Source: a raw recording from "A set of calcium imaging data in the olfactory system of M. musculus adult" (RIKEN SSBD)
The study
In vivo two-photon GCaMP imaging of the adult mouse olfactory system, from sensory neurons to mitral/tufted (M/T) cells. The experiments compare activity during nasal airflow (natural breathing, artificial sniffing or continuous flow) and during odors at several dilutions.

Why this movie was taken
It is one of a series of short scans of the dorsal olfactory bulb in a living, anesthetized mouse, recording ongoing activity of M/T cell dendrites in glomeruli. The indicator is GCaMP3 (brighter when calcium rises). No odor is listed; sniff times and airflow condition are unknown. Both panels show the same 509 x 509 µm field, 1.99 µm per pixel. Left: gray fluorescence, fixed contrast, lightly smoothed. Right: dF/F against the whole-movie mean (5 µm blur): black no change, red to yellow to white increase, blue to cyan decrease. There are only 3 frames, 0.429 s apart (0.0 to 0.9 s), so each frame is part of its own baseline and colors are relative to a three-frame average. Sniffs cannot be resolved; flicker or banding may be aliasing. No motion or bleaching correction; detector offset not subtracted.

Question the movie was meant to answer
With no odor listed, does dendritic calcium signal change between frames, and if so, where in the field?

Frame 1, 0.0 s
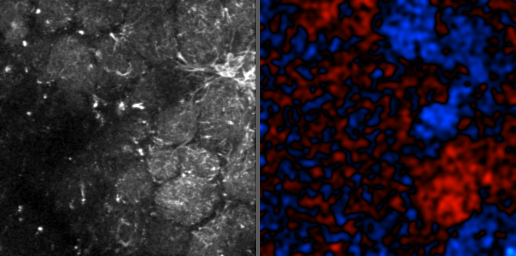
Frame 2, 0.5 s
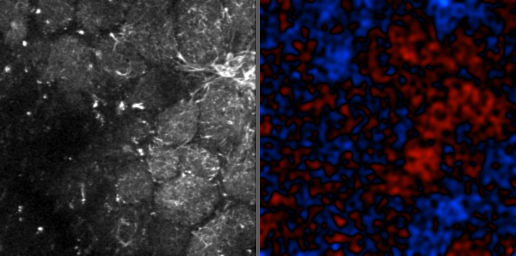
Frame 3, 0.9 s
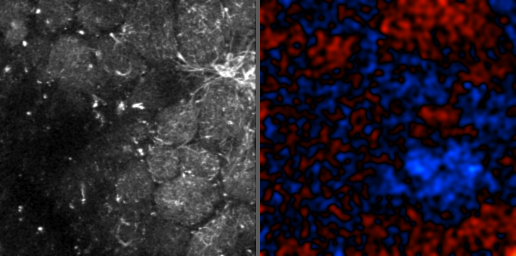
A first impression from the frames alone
Unwrapping the scan gives a near-regular high/low alternation that continues across frame borders. Seen: raised zones sit around the large lower glomerulus in frame 1, mid-field in frame 2, and at the top and again the bottom in frame 3. The low lower-corner tissue at the end of frame 1 is followed by low tissue at the top of frame 2. The raised corner at the end of frame 2 is followed by raised tissue at the top of frame 3. Inference: if lines run top to bottom with little dead time, zone centres read by eye fall about 0.3 to 0.37 s apart, or roughly 3 Hz. The notes compared frames but did not test this continuity. It suggests that much of the mosaic is one rhythm shared by M/T dendrites, probably breathing, rather than independent switching of glomeruli. The companion scans reported in the notes, at 2.7 to 2.8 Hz, agree. Only about three cycles are covered, and the three-frame baseline distorts the amplitudes.

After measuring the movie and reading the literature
Possible breathing-rate rhythm in a slow brain scan
In one three-frame scan of a mouse's smell-processing brain region, the patchwork of brighter and dimmer patches alternates about 2.8 times a second when read line by line, which is probably a breathing-rate rhythm mixed with separate changes in individual patches.

Mitral and tufted dendrites in the olfactory bulb receive input that rises and falls with breathing, even without odor. Each frame of this scan takes 0.43 s, about one breath, so its three frames look like glomeruli switching independently. The first reader proposed that much of the mosaic is one rhythm painted down the field by the scanning beam. No breathing trace exists, so breathing as the cause is untested, and the only other full-field scan opened does not pass the same glomerular tests.

The observation itself holds in this one movie. Read in time order, the row average has four troughs, 0.34, 0.36 and 0.36 s apart, and keeps its sign across both frame borders, though with about half the size. Lateral movement, bleaching and saturation are negligible, and separate column sets agree (r 0.94). The best sinusoid is 2.85 Hz, mostly from the right-hand columns.

Because each frame is part of its own baseline, alternation can arise by chance. Among 23 glomeruli, 15 lie within 60 degrees of the mean phase, and the shared fit beats independent frame shuffles (p=0.004), or about 0.01 in band with neighbours shuffled together. Simulated scans built from fast-strip traces give a fit this good at 2.6-3.0 Hz in 19-20% of cases with the rhythm present and about 1% without it. By fit quality alone, rhythm-free simulations match it in 4-9%, so chance is not excluded.

A reversed scan with a rhythm near 2 Hz fits this movie slightly better. The strips argue against it: phase advances downwards in 11 of 12 blocks, roughly as top-to-bottom scanning predicts. A second test asked whether each glomerulus brightens or dims as the beam crosses it. The gain was near one (0.94), with no left-right effect, but it depends on glomerulus 11: without it p is 0.076, and only 14 of 23 glomeruli agree in sign. I treat this as weak support.

The interpretation must also be narrowed. One shared sinusoid explains 53% of the row average but only 21% of the glomerular signal, and glomeruli crossed tens of milliseconds apart can move oppositely. In the strips the rhythm dominates 14 of 32 column blocks. The likeliest reading, about 70%, is a 2.8 Hz rhythm with varied phase and strength plus independent changes.

PMC7378796 already reports widespread, phase-varied sniff-locking without odor. The probable source, Iwata et al. 2017, could not be opened. What remains is a caution: this mosaic should not be read as independent switching without considering line timing. The biology is known.

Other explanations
1. Slow, independent glomerular changes only, arranged by chance (about 17%). For: strips carry strong 0.5-1.7 Hz activity; rhythm-free simulations match the in-band R2 in 4-9%; movie 34 is null. Against: shuffle tests and joint frequency-and-fit simulations, 0.9-1.5%. The slope test adds only weak evidence.
2. One uniform rhythm in one phase (about 3%). Against: R2 0.21, 8 of 23 phases over 60 degrees from the mean; glomeruli 5 and 4, crossed tens of ms apart, move +4.3% and -6.3% in frame 1.
3. Bottom-to-top scan with a rhythm near 2 Hz (about 4%). For: on this movie it fits slightly better, R2 0.24 against 0.21, and its predicted slopes suit as well (reverse r 0.58 at 1.9 Hz). Against: strip phase advance, if all files share a scan direction, and strip peaks at 2.7-2.9 Hz.
4. Axial motion or pulsation (about 4%). Lateral shifts are tiny but focus motion is untested; glomerulus-bounded patches of differing phase argue against it.
5. Display, averaging or baseline effects alone (about 2%). The three-frame mean forces each row to sum to zero, which helps produce alternation, and row averaging hides disagreement among glomeruli (R2 0.53 against 0.21). The fits, shuffles and simulations include the demeaning. The top-to-bottom scan itself is part of the proposed explanation.

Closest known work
Nearest opened: PMC7378796 (passages read). Baseline sniff-locking by two-photon imaging; 90.2% of OSN-terminal glomeruli in anesthetized mice and 67.5% of tufted cells lock, with tufted and mitral cells differing in phase; anesthetized sniff interval 412 ms. Same: ongoing sniff-rate calcium rhythm with varied phase. Differs: GCaMP6f, fast imaging, measured breathing, M/T somata rather than dendrites. Left as new: only the reading of line timing in a slow three-frame scan, not the biology.
PMC3610170 (passages read): MTC fluorescence follows single respirations in anesthetized mice, at 0.79 Hz; wide-field, GCaMP2.
PMC6597857 (passages read): artificial inhalation; few MTC somata respond to clean air.
PMC13116878 (passages read): glomerular basal activity depends on airflow; static map.
Iwata et al. 2017: probable source, not opened.

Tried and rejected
Frame order alone (only 6 orders). Row-average R2 alone (0.53, hides glomerular disagreement). Reversed scan on this movie alone (fits slightly better; set aside only because of the strips). Tile slope test (r 0.39, 42 tiles, not independent). Slope test as decisive evidence (rejected after a check: depends on glomerulus 11). The first, random-layout simulation (recovery 23-30% against 3-4%; observed R2 0.21 inside its rhythm-free range), replaced by the actual layout. Movie 34 with and without a linear trend (null; frame mean falls from 0.1815 to 0.1739).

